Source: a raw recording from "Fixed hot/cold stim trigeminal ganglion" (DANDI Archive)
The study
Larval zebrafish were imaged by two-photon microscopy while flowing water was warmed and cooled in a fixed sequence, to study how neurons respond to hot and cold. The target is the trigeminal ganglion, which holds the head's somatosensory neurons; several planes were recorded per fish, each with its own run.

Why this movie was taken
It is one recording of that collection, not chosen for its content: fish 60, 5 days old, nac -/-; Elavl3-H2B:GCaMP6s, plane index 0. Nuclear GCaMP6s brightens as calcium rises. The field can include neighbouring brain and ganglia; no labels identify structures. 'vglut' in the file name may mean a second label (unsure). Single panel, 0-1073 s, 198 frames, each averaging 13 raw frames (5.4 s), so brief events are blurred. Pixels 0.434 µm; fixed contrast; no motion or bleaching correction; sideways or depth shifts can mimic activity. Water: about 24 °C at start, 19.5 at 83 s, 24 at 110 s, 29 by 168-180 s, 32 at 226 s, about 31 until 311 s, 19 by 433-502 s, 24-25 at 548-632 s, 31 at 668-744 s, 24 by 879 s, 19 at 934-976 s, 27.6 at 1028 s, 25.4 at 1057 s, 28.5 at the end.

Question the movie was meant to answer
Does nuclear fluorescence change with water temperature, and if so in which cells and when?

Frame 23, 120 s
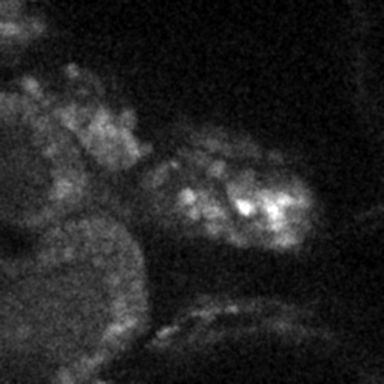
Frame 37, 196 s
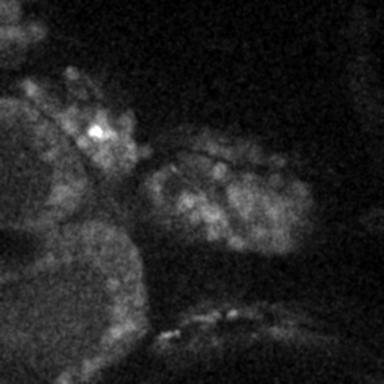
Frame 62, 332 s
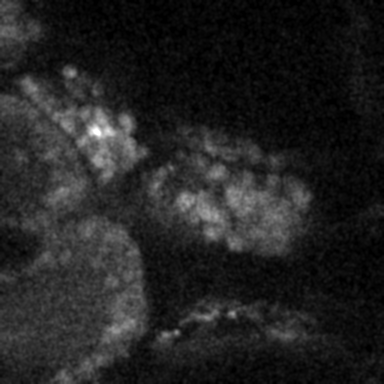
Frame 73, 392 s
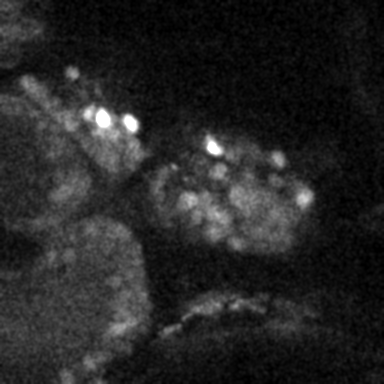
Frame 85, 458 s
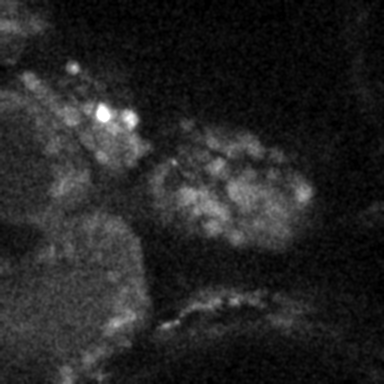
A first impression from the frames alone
A fixed ensemble bursts almost synchronously, mostly in warm water, without following temperature. Seen: the same constellation of nuclei brightens within one 5.4 s step and falls within about one step at 120, 643 and 1008 s, with nuclei between them nearly unchanged. The notes place about 18 of 23 bursts at 26 °C or above and find none through the long cold and the 24-25 °C hold. Established: teleost trigeminal neurons detect touch and heat, and ganglion cell bodies are not known for strong mutual excitatory coupling. Inference: a common external event, such as a heat-provoked movement or self-touch, is the simplest synchroniser, with warmth raising its probability. Warmth-gated excitability or coupling within the ganglion is the less expected alternative.

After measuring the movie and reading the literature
Sensory neurons fire together, often as head jerks
In one young zebrafish, about a dozen nuclei, nearly all in one sensory ganglion, flashed together 23 times, 18 of them in warm water, and 11 of the 23 flashes fell on a clear small jerk of the head, so they may report the fish's own movements rather than temperature, though no behaviour was recorded to prove it.

What is seen. In the larger ganglion of this fish a fixed set of nuclei lights up together while nuclei between them stay dark. After drift correction I count 23 bursts, 18 at 26 C or above; none falls between 321 and 642 s. Twelve of 71 ROIs form the set, eleven in the large ganglion, though not every member joins every burst. Most bursts rise and fall within a frame or two. Warmth is not required: five bursts fall below 26 C, and one of the largest comes at 70 s, in water cooling through 20.6 C.

Temperature is not what they follow: on the flat 31 C plateau they recur irregularly. Movement coincides in part. The brain, registered apart from the ganglion, jerks sideways by about half a pixel on average in the burst frame. This exceeds all 192 circular shifts, holds within warm frames, and holds on later bursts when its direction is learned from earlier ones (8 warm bursts, p=0.002). Five non-member ROIs show no such jerk at their own events. Yet only 11 of 23 bursts have a jerk beyond 0.4 px, five have none in that direction, four of 15 such jerks bring no burst, and simple step size was mostly uninformative in warm frames.

Could the recording have made this? Averaging 13 raw frames blurs each burst and jerk into one 5.4 s sample and hides their order; fixed contrast clips the brightest pixels, so large amplitudes are lower bounds. Neither makes some nuclei brighten threefold and their neighbours not at all, with shifts of about a pixel or less.

Other fish. Warm bursts in a ganglion subset occur in three of four other fish (29 of 31 bursts at 26 C or above, none below 22 C), beyond shuffled traces; two planes of the fourth fish show none. The displacement link is clear in one of those three and fails the warm-only test in two.

What is untested. Cause. The reader's own account, that warm or changing water makes the larva move and movement excites mechanosensory neurons, remains the simplest; I give it about 65%. There is no tail record, no paralysis and no identity label. Central motor drive, a sensory volley that triggers the twitch, and intrinsic bursting survive. The nearest paper I opened, PMC10423815, reports strong trigeminal transients in paralysed larvae, so paralysis is the deciding test.

The dataset record states no result, and I found no paper for it. New here is only the recurring warm-favoured ensemble and its partial link to displacement. Practical point: in these fish, some nuclei that look warm-activated may be movement-activated.

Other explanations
1. Central motor-timed drive (efferent or corollary) instead of mechanical reafference: same coincidence; needs paralysis. Lateral line efferents suppress hair-cell output during fictive swimming (PMC6947483), the opposite sign. About 13%.
2. Sensory volley first, twitch second: not excluded at 5.4 s per frame. About 10%.
3. Intrinsic or coupled ganglion bursting with warmth-gated excitability: isolated neonatal mouse trigeminal ganglion has spontaneous activity with a few correlated, mostly nearby pairs, and paralysed larvae show spontaneous trigeminal transients. It would not predict brain displacement, but about half the bursts lack a clear one. About 9%.
4. Direct phasic heat response: against, bursts on the flat plateau and a very large one at 20.6 C while cooling. In other fish some bursts at warming onset could be this. About 2%.
5. Motion or depth artefact: against, unchanged interleaved nuclei, and up to 3-fold brightening with shifts of about 1 px or less. A depth shift was not measured directly. About 1%.
6. Identity: the ganglion may include anterior lateral line or statoacoustic cells; no label decides. This changes the modality only.

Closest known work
Nearest: PMC10423815 (Brehm 2023, opened in part): GCaMP6s imaging of larval zebrafish trigeminal and lateral line neurons; touch-responsive trigeminal subtypes and 'strong spontaneous calcium transients' of unknown source, suggested intrinsic or efferent. Same: strong trigeminal transients without delivered touch. Differs: fish paralysed with alpha-bungarotoxin, so not movement-evoked, which counts somewhat against my reading; the passages read give no ensemble, temperature or movement relation. Left as new: a recurring fixed subset, more frequent in warm water, coinciding with displacement in part of its bursts.
PMC9522796 (opened in part): isolated neonatal mouse trigeminal ganglion, some correlated neighbours; most unsynchronised; no warmth or movement link.
PMC5499942 (opened in part): mechanosensory feedback shapes larval zebrafish locomotion; spinal, no trigeminal imaging seen.
PMC4179717 (opened in part): touch interneuron gated during embryo movement; downstream cell.
PMC6947483 (opened in part): lateral line suppression during fictive swimming; posterior line, opposite sign.
PMC12151342 (opened in part): mixed thermal and motor coding; the passages read do not treat the ganglion.
PMC6625980 (opened in part): mouse DRG more active awake, follows pain behaviour.

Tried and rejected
Median-filter baseline gave 20 bursts because close bursts lifted it; percentile baseline gave 23. Frame-to-frame step in warm frames: not significant for two of three regions. Signed sideways excursion was chosen after several measures; hence the held-out and unsigned tests. Vertical excursion: weak in the brain (warm p=0.035), absent in the arc and left region. Sharpness loss: brain only. First-component ensemble failed on one movie, replaced by seed correlation. In a check all other fish were given fish 50's temperatures; repeated with their own in a check, changing no burst count. My first draft called the motion link significant in three other fish; the stricter tests leave one clear and two weak.

